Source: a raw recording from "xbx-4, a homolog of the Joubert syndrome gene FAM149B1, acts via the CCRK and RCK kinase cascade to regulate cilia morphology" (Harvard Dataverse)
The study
The authors examine XBX-4, the C. elegans homolog of the Joubert syndrome protein FAM149B1, in sensory cilia. They film GFP-tagged XBX-4 in AWA, amphid and phasmid neurons of live wild-type worms and dyf-18 mutants (DYF-18 is the CCRK kinase), for kymographs and particle velocities.

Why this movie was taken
It is one of many recordings in the collection, a wild-type one of the head at the cilia of the AWA olfactory neuron. The deposit includes recordings used for kymographs and others filed as not moving or discarded; which group this one belongs to is not stated. Grey is XBX-4::GFP (488 nm) from a gpa-4-derived AWA promoter (promoter and tag order inferred from the file name); dendrites and autofluorescence may also appear. Single plane, 179 frames, 0.301 s apart, 0 to 53.5 s; 512 x 512 px, 0.133 µm per pixel (field about 68 µm). No stimulus is recorded; age, immobilisation and orientation are unknown. Lightly smoothed, fixed contrast (gamma 0.8; brightest spots may clip), no bleach correction. Probably motion-aligned by the authors, so shifting black borders and whole-image jumps or rotations can be artefacts.

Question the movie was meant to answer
Does XBX-4::GFP signal change position along the AWA cilia over time, and if so, in which direction and how fast?

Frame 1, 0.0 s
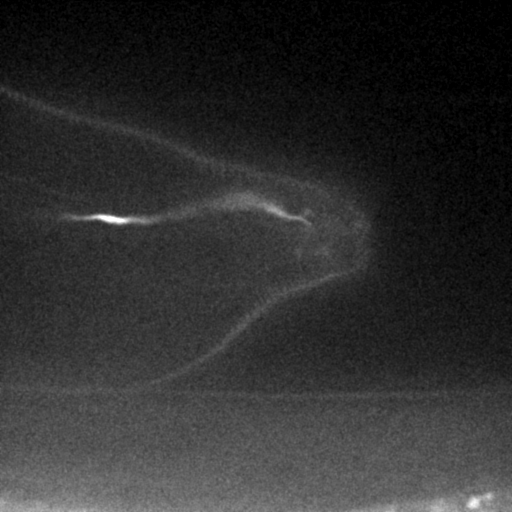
The AWA olfactory neuron sends a dendrite to the nose, where its cilium lies in the amphid sheath glia and carries the receptors for attractive odours such as diacetyl. In reconstructions by electron microscopy, the AWA cilium runs as a single shaft for only a micrometre or two beyond its transition zone, then splits into as many as 80 branches that spread into the neighbouring lips (PMC3965213). In *C. elegans* cilia generally, intraflagellar transport (IFT) maintains the microtubule axoneme: kinesin-2 motors carry cargo to the tip and dynein-2 returns it, usually at about a micrometre per second. In AWA, an IFT-B subunit has been seen moving in the primary stalk but very rarely in the thin branches (PMC11593760). CCRK-family kinases such as DYF-18 shape cilia. This recording asks whether XBX-4 travels along the cilium, as an IFT passenger would, or stays put or diffuses.

XBX-4::GFP is already unevenly distributed along AWA. The process tapers to a fork about 9 µm behind the front of the head, with faint strands beyond it in the nose, so the fork is probably the first branch point and the unbranched ciliary stalk the few micrometres just behind it; other work puts the whole stalk at about 2.5 µm (PMC11593760). The brightest stretch lies about 26 µm behind the fork, far too distant for that stalk, so it is most likely dendrite, although no base marker confirms this.

Between them the process looks dim and then hazy. There it is about three times wider than at either sharp stretch, so it probably arcs out of the focal plane, and its weak signal need not mean less XBX-4. The faint head outline is probably cuticle autofluorescence. A single frame cannot separate moving from anchored XBX-4.

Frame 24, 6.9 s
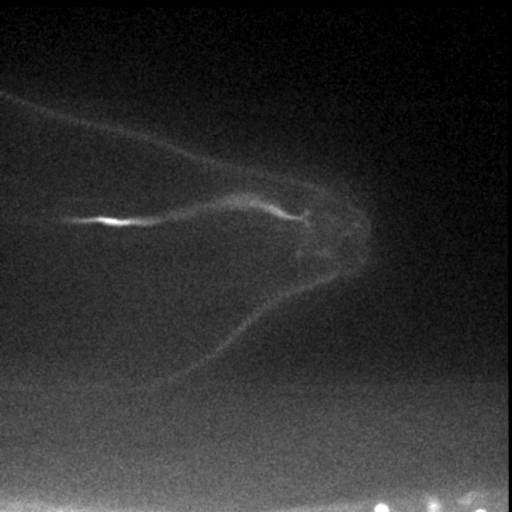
AWA holds most of its XBX-4 in place over these seven seconds. The bright posterior stretch stays about 26 µm from the distal fork, and the weak middle, hazy bend and brighter distal stretch keep their order. A block of cargo moving at about 1 µm/s would have advanced roughly 7 µm, so the posterior pool is not travelling as a unit. It may be anchored, exchange molecules while its overall level stays steady, or simply be unbound protein filling the dendrite.

The more telling place for IFT is the short stalk just behind the fork, which a particle at 1 µm/s would cross in about 2 to 3 s. No particle track crosses it here, nor the process behind it. Faint particles could still be hidden by the resident signal, so the interval gives neither direction nor speed. The posterior stretch dims by several percent while the surrounding autofluorescence dims too, which points to bleaching rather than XBX-4 leaving. The fine strands across the nose vary in clarity without evident growth or retraction, as expected for thin branches near the edge of focus.

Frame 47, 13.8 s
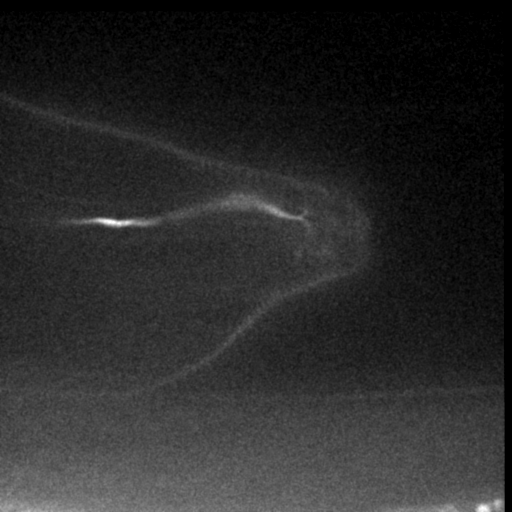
AWA keeps its XBX-4 distribution essentially unchanged for another seven seconds. The posterior stretch remains about 25 to 26 µm from the distal fork, with the dim middle and hazy bend between them. Every part of the process keeps its place, so most visible XBX-4 is retained, exchanges evenly or fills the neuron without directed flow. The posterior stretch goes on dimming slowly, by a few percent, and the autofluorescence around it falls in parallel, which supports gradual bleaching. No particle track crosses the stalk or the process behind it, so individual IFT movements remain unresolved.

The fork is clear, with one short prong and another curving across the nose, which supports real branching. The strands beyond it come and go between single views but keep the same places, forming a faint network across the nose. That fits AWA's tree of ciliary branches crossing the focal plane, although nose autofluorescence may add to it; the fork is then the branch point and not the ciliary tip. Meanwhile the faint boundary and bright granules outside the head shift as image alignment compensates for slight head movement, and do not report XBX-4 transport.

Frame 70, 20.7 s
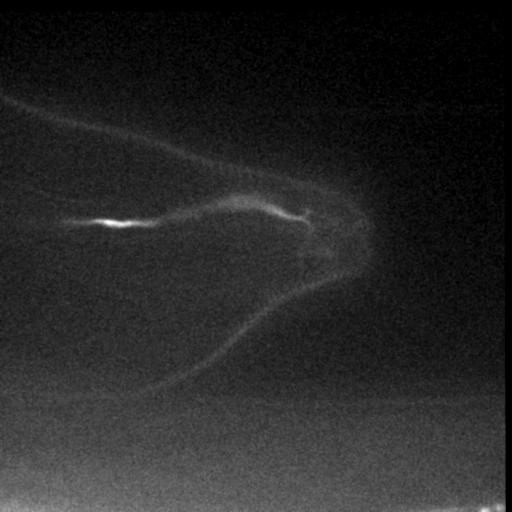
AWA continues to hold its XBX-4 in the same pattern. The bright posterior stretch still lies about 25 to 26 µm behind the fork, and neither it nor the hazy bend spreads toward the other. This pool is a standing one: XBX-4 there is bound, replaced as fast as it leaves, or free in the dendrite at a steady level. In almost 21 s, particles at 1 µm/s could have crossed the short stalk behind the fork several times over, yet no track is visible there; a faint moving fraction could still pass unseen.

The fork keeps both its short prong and its curved one, so the earlier changes in clarity were probably focus rather than remodelling. A very thin strand beside the posterior stretch is a little easier to see now, though it was faintly present before. It converges forward on the bright process, so it may be another labelled process in the same amphid bundle or a backward-running AWA branch; the partner AWA or autofluorescence is also possible.

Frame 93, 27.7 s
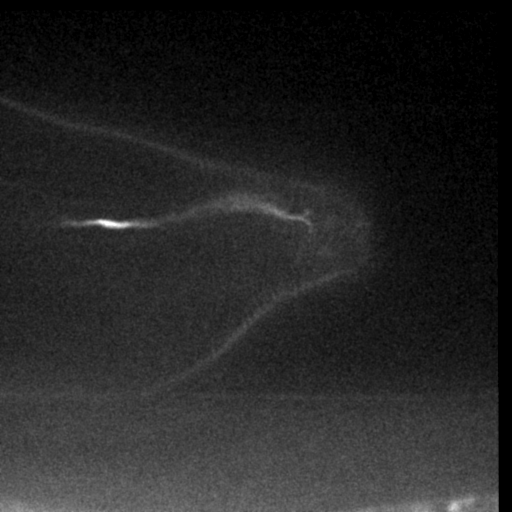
The head moves slightly and carries AWA with it, while XBX-4 keeps its standing pattern. Between about 24 and 26.5 s the posterior stretch shifts back by roughly 0.3 µm relative to the fork, to about 25.9 µm, and then holds there. Its front end dims slightly, without a matching gain farther forward. The stretch moves as one piece and stops, which fits a small tilt or stretch of the head better than release or retrograde transport of XBX-4. The thin strand beside it fades and returns, as a process grazing the focal plane would.

No particle track crosses the ciliary stalk or the process behind it, so direction and speed remain unmeasured. Rod-like amphid cilia are only about 7 µm long in other work and the AWA stalk is shorter still (about 2.5 µm, PMC11593760), so a pool 26 µm behind the fork is best read as dendritic. What it holds says little about IFT, which runs inside the cilium.

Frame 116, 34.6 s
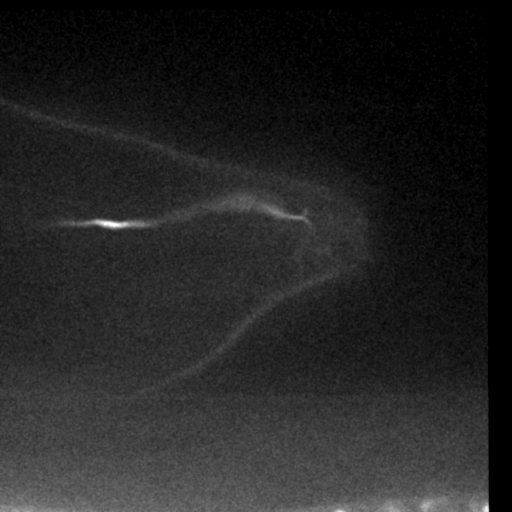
AWA still holds its XBX-4 in the same standing pattern, with no net shift in either direction. The posterior stretch stays about 25.9 µm behind the fork, and the middle remains weak. The slight dimming at the front of the posterior pool has not progressed, which argues against sustained XBX-4 release. Binding to a fixed structure, balanced exchange or unbound protein filling the dendrite would all fit. No particle track crosses the sharply focused stalk behind the fork, so any moving fraction is probably faint; the middle stretch is a poorer test because it lies out of focus.

The process behind the posterior pool can be traced slightly farther back as a thin taper, while the curved prong and the thin neighbouring strand fade. Small focus changes explain these better than growth or loss. That taper shows the neuron continuing posteriorly, as expected if the bright pool is a stretch of dendrite rather than the cilium base. The head outline bends slightly, probably from slow body movement rather than transport.

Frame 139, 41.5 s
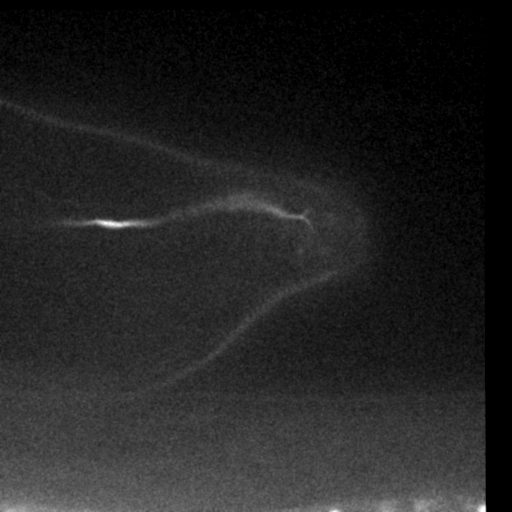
AWA still shows no net movement of XBX-4. The posterior stretch stays about 26 µm behind the fork and the middle remains dim. At the movie's 0.3 s spacing, cargo at 1 µm/s would shift only about 0.3 µm from view to view, so a particle even a fifth to a third as bright as the resident signal should leave a slanted track along the stalk or the bend behind it. None appears. This argues against large, conspicuous trains, though not against faint particles or exchange of single molecules.

The distal bend and stalk look slightly dimmer while the posterior pool is almost steady, with no compensating gain elsewhere, so mild bleaching or defocus is likelier than XBX-4 passing from one to the other. The curved prong sharpens again, and the thin strand near the posterior stretch faintly reappears. Their return supports the earlier view that these fine processes drift through focus rather than grow or retract.

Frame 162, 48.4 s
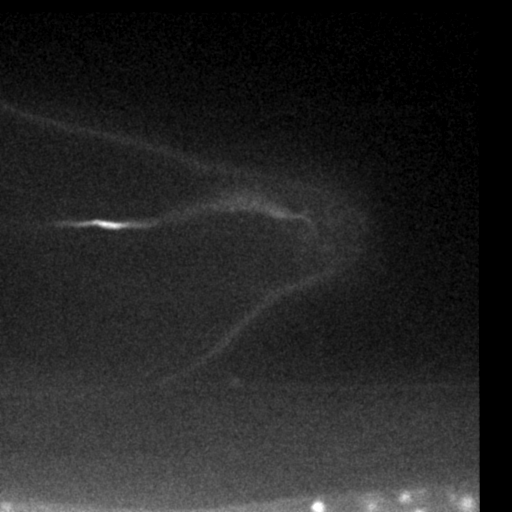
The head shifts abruptly near the end of this interval, and AWA's XBX-4 pattern moves with it. For the first six seconds nothing changes. Then, between about 47.6 and 48.2 s, the posterior stretch moves back by roughly 0.4 µm relative to the fork, to about 26.2 µm, and its kinked shape and trailing taper move with it. Its front dims as its rear brightens, and the bend and stalk blur and dim within the same fraction of a second. A tilt or stretch of the head explains such a simultaneous change along the whole process better than retrograde IFT, which should carry discrete particles past resident XBX-4 rather than displace the whole pool. The step works out at roughly 0.7 µm/s, close to an IFT speed, so in a kymograph this tissue movement could be mistaken for transport.

The short prong of the fork fades and the curved one becomes hazy, consistent with the nose leaving focus rather than branches retracting. No particle track crosses the stalk before the shift, so any moving fraction remains unresolved.

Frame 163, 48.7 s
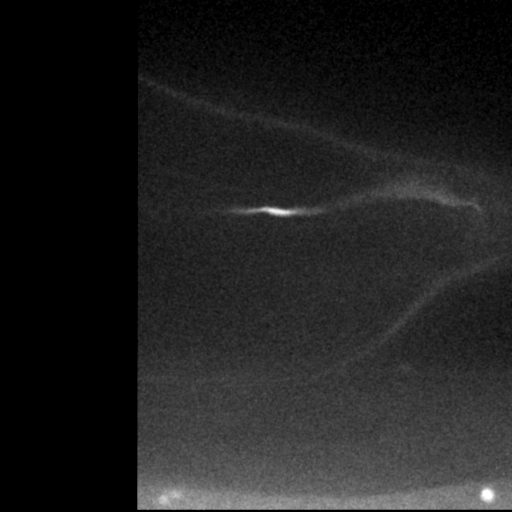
AWA does not redistribute XBX-4 in this 0.3 s step. The posterior concentration, its kink and thin taper, the bend, the fork and the head outline all shift forward together by about 22 µm, and so do the granules outside the worm. Worm movement should carry the head past those granules, so this is an image-alignment jump rather than biology. It would also imply about 75 µm/s, far beyond any known IFT motor.

Within the neuron, the posterior pool stays about 26 µm behind the fork, with the same shape and the dim middle between them. The standing XBX-4 pattern therefore holds. Cargo at 1 µm/s would move only 0.3 µm between these consecutive frames, so a bright punctum should be easy to match, yet none stands out in the middle stretch. Faint or sparse movers remain possible. The curved prong is still hazy, and part of the nose now lies outside the field, so its absence is not retraction.

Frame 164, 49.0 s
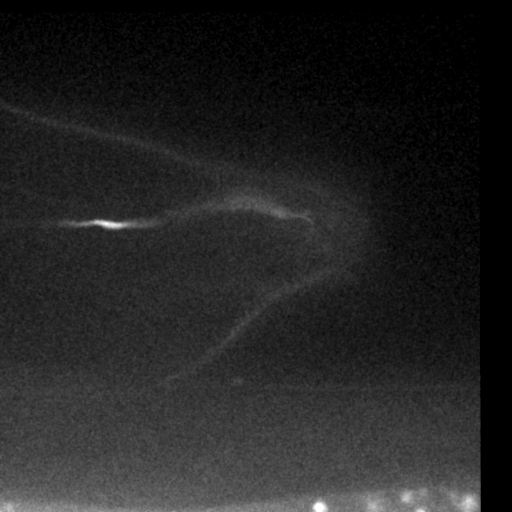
AWA's XBX-4 pattern is unchanged over this 0.3 s step. The alignment jump has reversed, carrying the posterior concentration, bend, fork, head outline and outside granules back together by about 22 µm. That shared return confirms the previous displacement was registration error, so neither step should count as anterograde or retrograde transport in a kymograph.

Relative to the neuron's own landmarks, the posterior pool keeps its kink and taper and stays about 26 µm behind the fork. No new gap or bright punctum appears along the process, but so short a step cannot separate bound XBX-4 from protein that exchanges evenly or diffuses without changing the pattern, and faint or sparse movers remain unresolved.

The nose is back in view, and the fork's end still curves toward it, with the haze beyond too weak to trace as branches while the nose is out of focus. The fork lies almost 9 µm behind the front of the head, which fits the first branch point of the cilium rather than its tip.

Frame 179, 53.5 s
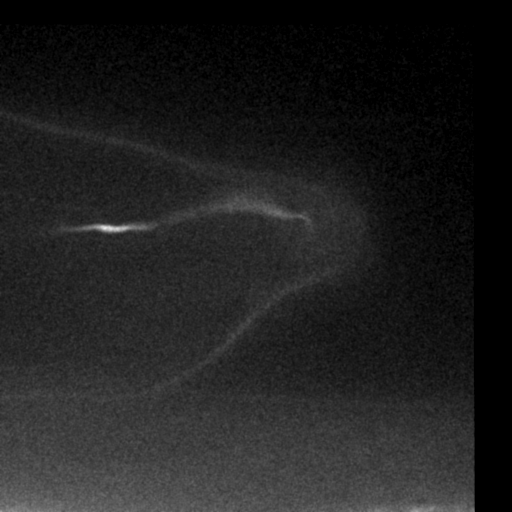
AWA ends the recording with its XBX-4 still in the standing pattern. The posterior stretch remains about 26 µm behind the fork, the middle stays weak, and no particle track crosses the process. The kink in the posterior stretch gradually flattens and its rear taper becomes harder to trace, with no matching gain toward the nose. Over the last few seconds the posterior stretch and the head margin beside it swing sideways together by about 0.4 µm relative to the fork, and the outside granules slide away from the head. Slow bending or tilting of the worm, partly compensated by alignment, therefore explains the change in shape better than XBX-4 transport.

Since the start, the posterior stretch and the tissue autofluorescence have both faded by about a quarter, so most of that loss is probably bleaching. The stalk has faded by about a third, the extra part probably because the nose went out of focus near 48 s. In 53.5 s, particles at 1 µm/s could have crossed the short stalk about twenty times, yet no track appears there. Most visible XBX-4 is therefore anchored, exchanged evenly or free at a steady level. The movie gives no transport direction or speed; faint or sparse IFT remains possible.

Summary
AWA is an olfactory neuron whose dendrite ends near the nose in a branched cilium. In cilia, kinesin-2 and dynein-2 carry IFT cargo along the axoneme at about 1 µm/s. In AWA, other work finds IFT almost only in the unbranched stalk, which is about 2.5 µm long (PMC11593760). Here AWA keeps its XBX-4 in a standing pattern from 0 to 53.5 s: a sharp, bright posterior stretch, a dim middle, a hazy bend, and a distal stretch that tapers to a fork about 26 µm ahead of the posterior pool. At that distance the pool is most likely dendritic, and the ciliary stalk is probably the few micrometres just behind the fork. The pattern could be anchored XBX-4, even exchange, or unbound protein filling the neuron.

The changes that do occur look mechanical or optical. The posterior stretch shifts back relative to the fork by about 0.3 µm near 25 s and by about 0.4 µm between 47.6 and 48.2 s, the second time as the whole distal process blurs, so the head probably tilted or stretched. The neuron, head and outside granules jump about 22 µm together at 48.7 s and return at 49.0 s, which is an alignment error. The posterior stretch and tissue autofluorescence both fade by about a quarter over the movie, as bleaching would cause; the stalk fades by about a third, with an extra drop when the nose leaves focus.

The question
The movie answers this for bulk signal: XBX-4::GFP shows no sustained net movement along AWA. A motion-corrected kymograph of all 179 frames contains only vertical bands, with no slanted track in the posterior stretch, middle, bend or stalk. Artificial particles moving at about 1 µm/s and adding 20 to 30 percent of the local signal were recovered in that kymograph, so isolated particles that bright should have been seen. Direction and speed therefore cannot be given. That is not evidence that IFT is absent: fainter or crowded particles, single molecules, and movement in the thin branches would be missed. The shifts near 25 and 48 s and the 48.7 s jump must not be scored as transport.

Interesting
First, the brightest XBX-4 lies about 26 µm behind the fork and persists throughout. I am confident of the pattern and fairly confident that it is dendrite, because AWA's stalk is so short, but no marker shows the base. A transition-zone marker would locate it, and photobleaching would separate anchored from freely diffusing XBX-4.

Second, the dim middle lies between two sharper stretches. The process there is two to three times wider, so much of the dip is probably focus, and real XBX-4 compartments are not established. Z-stacks with a membrane or soluble marker in AWA would normalise for volume and focus.

Third, XBX-4 reaches the fork and probably the branches beyond. Faint strands keep the same places across the nose from the first seconds until about 47 s, and other wild-type animals in this collection show similar branch trees. Whether IFT delivers XBX-4 there is unknown; it might enter by diffusion. Two-colour imaging with an IFT-B protein such as OSM-6, focused on the stalk, and photobleaching of single branches would test this.

